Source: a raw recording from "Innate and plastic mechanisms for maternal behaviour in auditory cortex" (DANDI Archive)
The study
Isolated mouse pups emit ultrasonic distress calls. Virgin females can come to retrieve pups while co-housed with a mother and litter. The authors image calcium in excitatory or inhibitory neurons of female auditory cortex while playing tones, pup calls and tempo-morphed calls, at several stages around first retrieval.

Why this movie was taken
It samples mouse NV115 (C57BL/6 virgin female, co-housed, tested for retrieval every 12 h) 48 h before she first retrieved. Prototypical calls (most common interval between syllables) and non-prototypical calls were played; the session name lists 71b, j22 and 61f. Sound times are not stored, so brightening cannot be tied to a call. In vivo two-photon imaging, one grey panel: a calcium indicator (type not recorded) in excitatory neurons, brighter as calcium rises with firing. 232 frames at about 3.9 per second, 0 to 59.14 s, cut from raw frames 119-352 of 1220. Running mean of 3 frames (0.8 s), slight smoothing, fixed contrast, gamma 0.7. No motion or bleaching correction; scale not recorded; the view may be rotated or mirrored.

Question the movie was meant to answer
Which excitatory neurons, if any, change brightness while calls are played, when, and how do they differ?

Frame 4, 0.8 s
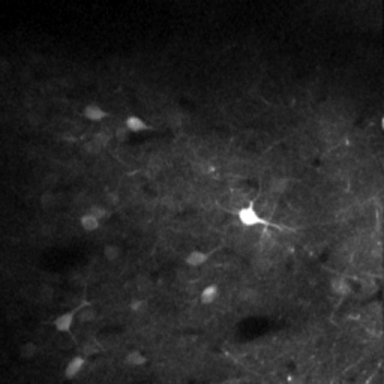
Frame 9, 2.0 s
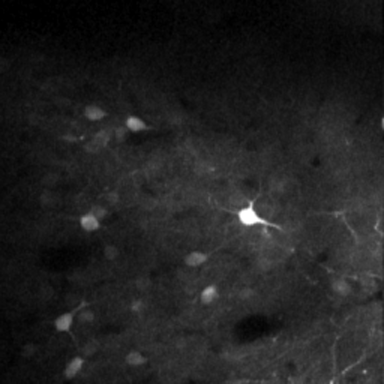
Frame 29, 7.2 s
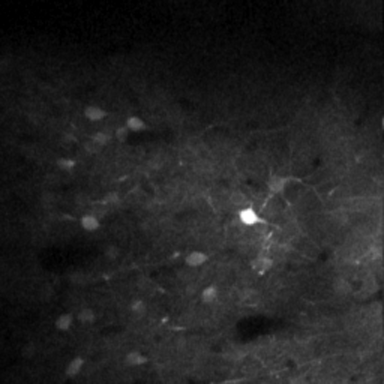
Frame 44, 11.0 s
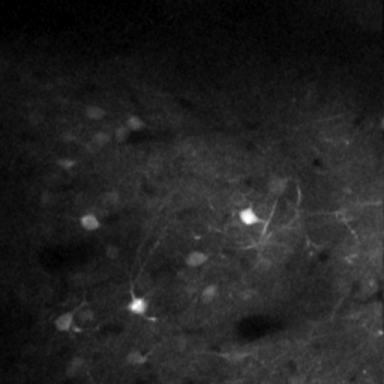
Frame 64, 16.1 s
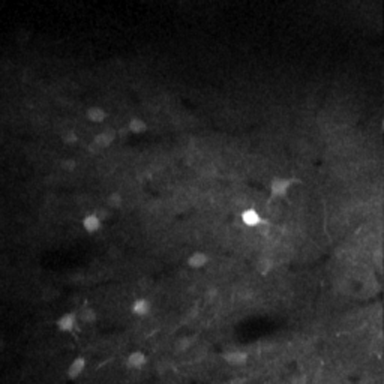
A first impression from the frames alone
A widely separated group seems to come on together repeatedly (about 2, 12, 42 and 54 s). Frames: the soma above the vessel gap rises near 1.8, 11.8, 42.5 and 54 s. In the same panels the branched right-edge arbor is lit along the same path, and the lower-left neuron is raised (1.5, 12-15, 42, 53-54 s). My summary called firing almost uncorrelated on average, but an average over all pairs can hide a small recurring group. Inference: shared input, a repeated sound or a brief network state could recruit these cells together. The match is loose: the arbor also lights near 17-18 s with the right-hand soma, and the lower-left neuron also fires near 27 and 32 s without the left-hand soma. The right-edge soma of origin is not seen.

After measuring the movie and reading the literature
Three distant structures brighten together, perhaps by chance
Two well-separated nerve cells and a branched fibre in a mouse's auditory cortex brighten together at four of the five moments when the first cell lights up, but so many structures flicker in this view that an equally good threesome would usually turn up by luck, and the fibre does not stay with the group in two other clips of the same mouse.

Two decisive tests cannot be run: coincidence over the full 1,220 frames, and comparison with sound times. Two that could be run went against a fixed trio: correction for selection, and the same structures in other clips.

What is seen: Left, a soma above a vessel, brightens five times in 59 s. At 4 of 5 onsets (about 1, 11, 42 and 54 s) a thick-dendrite neuron at lower left (LL) and a branched process near the right edge brighten too. The image does not shift or brighten as a whole then, and the two somata appear as cell-shaped objects in difference maps. At the fifth and largest onset, 56 s, neither partner rises. The arbor rises at 17 s without a Left onset, when the right-hand soma fires, and LL rises at other times.

As a nominated trio, the match beats shifted traces (0 of 3,000). But it was nominated because it matched. Among 3,276 possible trios, surrogates give one at least as good 96% of the time. The correction is strict, as the reader did not choose the top trio, but it removes the claim of proof. Thresholded onset matching is also weak (p=0.05-0.16).

Other clips were a fairer test, with structures chosen beforehand. In 707, LL joins 2 of 4 Left onsets, the arbor 2 of 4, both 1 of 4, none beyond chance; its correlations hang on one event each. In 716, the soma that best matches Left has one event, shared with LL during a broader event; the arbor, probably identified, does not follow (r=-0.04). In all, LL joins 7 of 10 Left onsets, the arbor 6, both 5, and 4 of those 5 come from the suggesting clip. Structures over 100 px apart are co-active more than shifted traces predict in 5 of 5 movies, although in 707 their mean correlation is not raised.

What is untested is cause. My reading, inferred at about 45%: Left and LL are loosely coupled in a weakly coordinated population, and the arbor's match is mostly luck. Chance alone is close behind. A shared call remains possible but has no support: pooled onsets show no period. A general arousal state fits poorly, as the other cells do not follow the trio.

The 0.8 s averaging blurs timing but cannot create matched rises seconds apart; the short excerpt limits the count. Co-active groups in auditory cortex are well described (PMC9534770; PMC12685297); only the identity of this pair would be new. The source paper could not be read.

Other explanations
1) Chance alone, picked from thousands of trios, about 37%. For: 96% surrogate result; arbor fails in 707 and 716; pair evidence elsewhere is one event each. Against: LL at 7 of 10 Left onsets; general excess of co-active pairs. 
2) Shared sound, about 10%, untested because sound times are absent. For: calls were played; uneven spacings of about 10, 31 and 12 s would fit mixed order. Against: no significant period in pooled onsets (R 0.23 v null-95% 0.35; 707 0.32 v 0.35), a test of strict periodicity only. 
3) Brief arousal or movement state, about 6%, untested (no behaviour record). For: the 716 event is widespread. Against: in the main clip the rest does not follow the trio. 
4) Motion, focus or brightness artefact, about 1%: against, a check. 
5) The arbor belongs to Left or LL, about 1%: against, own 17.4 s event and a gap of ~250 px; not traced. 
The right soma may contribute to the arbor signal (R-arbor r=0.39, p=0.029).

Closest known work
Nearest: PMC9534770 (passages opened), synchronous population events and evoked or ongoing assemblies in mouse auditory cortex by two-photon GCaMP6s. Same: co-active groups; differs: up to 1,200 cells, known sound times, repeats. Left as new: only the identity of this pair in this mouse, which is not a new principle. Also opened in passages: PMC8376248 (circular-shift test, stable and transient ensembles over weeks, visual cortex); PMC7893178 (ensembles in rat auditory cortex, spontaneous and evoked, electrophysiology); PMC12685297 (sparse, variable, intermingled co-tuned ensembles, tones and holography); PMC5830453 (sparse pup-call-responsive neurons, no co-firing trio); PMC8387235 (photometry, mentions call-sensitive ensembles forming).

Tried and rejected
Tests that the claim needs: (a) coincidence over all 1,220 frames, cannot be run, only the 232-frame excerpt is here; (b) comparison with sound times, cannot be run, not stored; (c) selection-corrected surrogates, run, came out against (96%); (d) same cells in other clips, run, against the trio (0 of 2); (e) arbor in 716, run on request, against. 
Motion or brightness step rejected. Pooled onset periodicity: none. Population state: no correlation with trio. Left-seed pixel map in main not significant (39 far pixels >0.5 v null-95% 40.85, p=0.067); in 707 p=0.048. 
Errors corrected: first arbor masks were offset by the title bar; first Left position in 716 was ~8 px off. Positive controls: two arbor branches correlate 0.54; the shared 716 event gives 0.70-0.84. 
Processing: the 3-frame mean (0.8 s) and smoothing blur onsets, so order within ~1 s is not resolved and near-coincidences look tighter; they cannot create separate matched rises seconds apart. The 59 s excerpt limits the count to 5 onsets and may have favoured lively stretches. Single-plane imaging can overlap processes, which matters for the arbor.

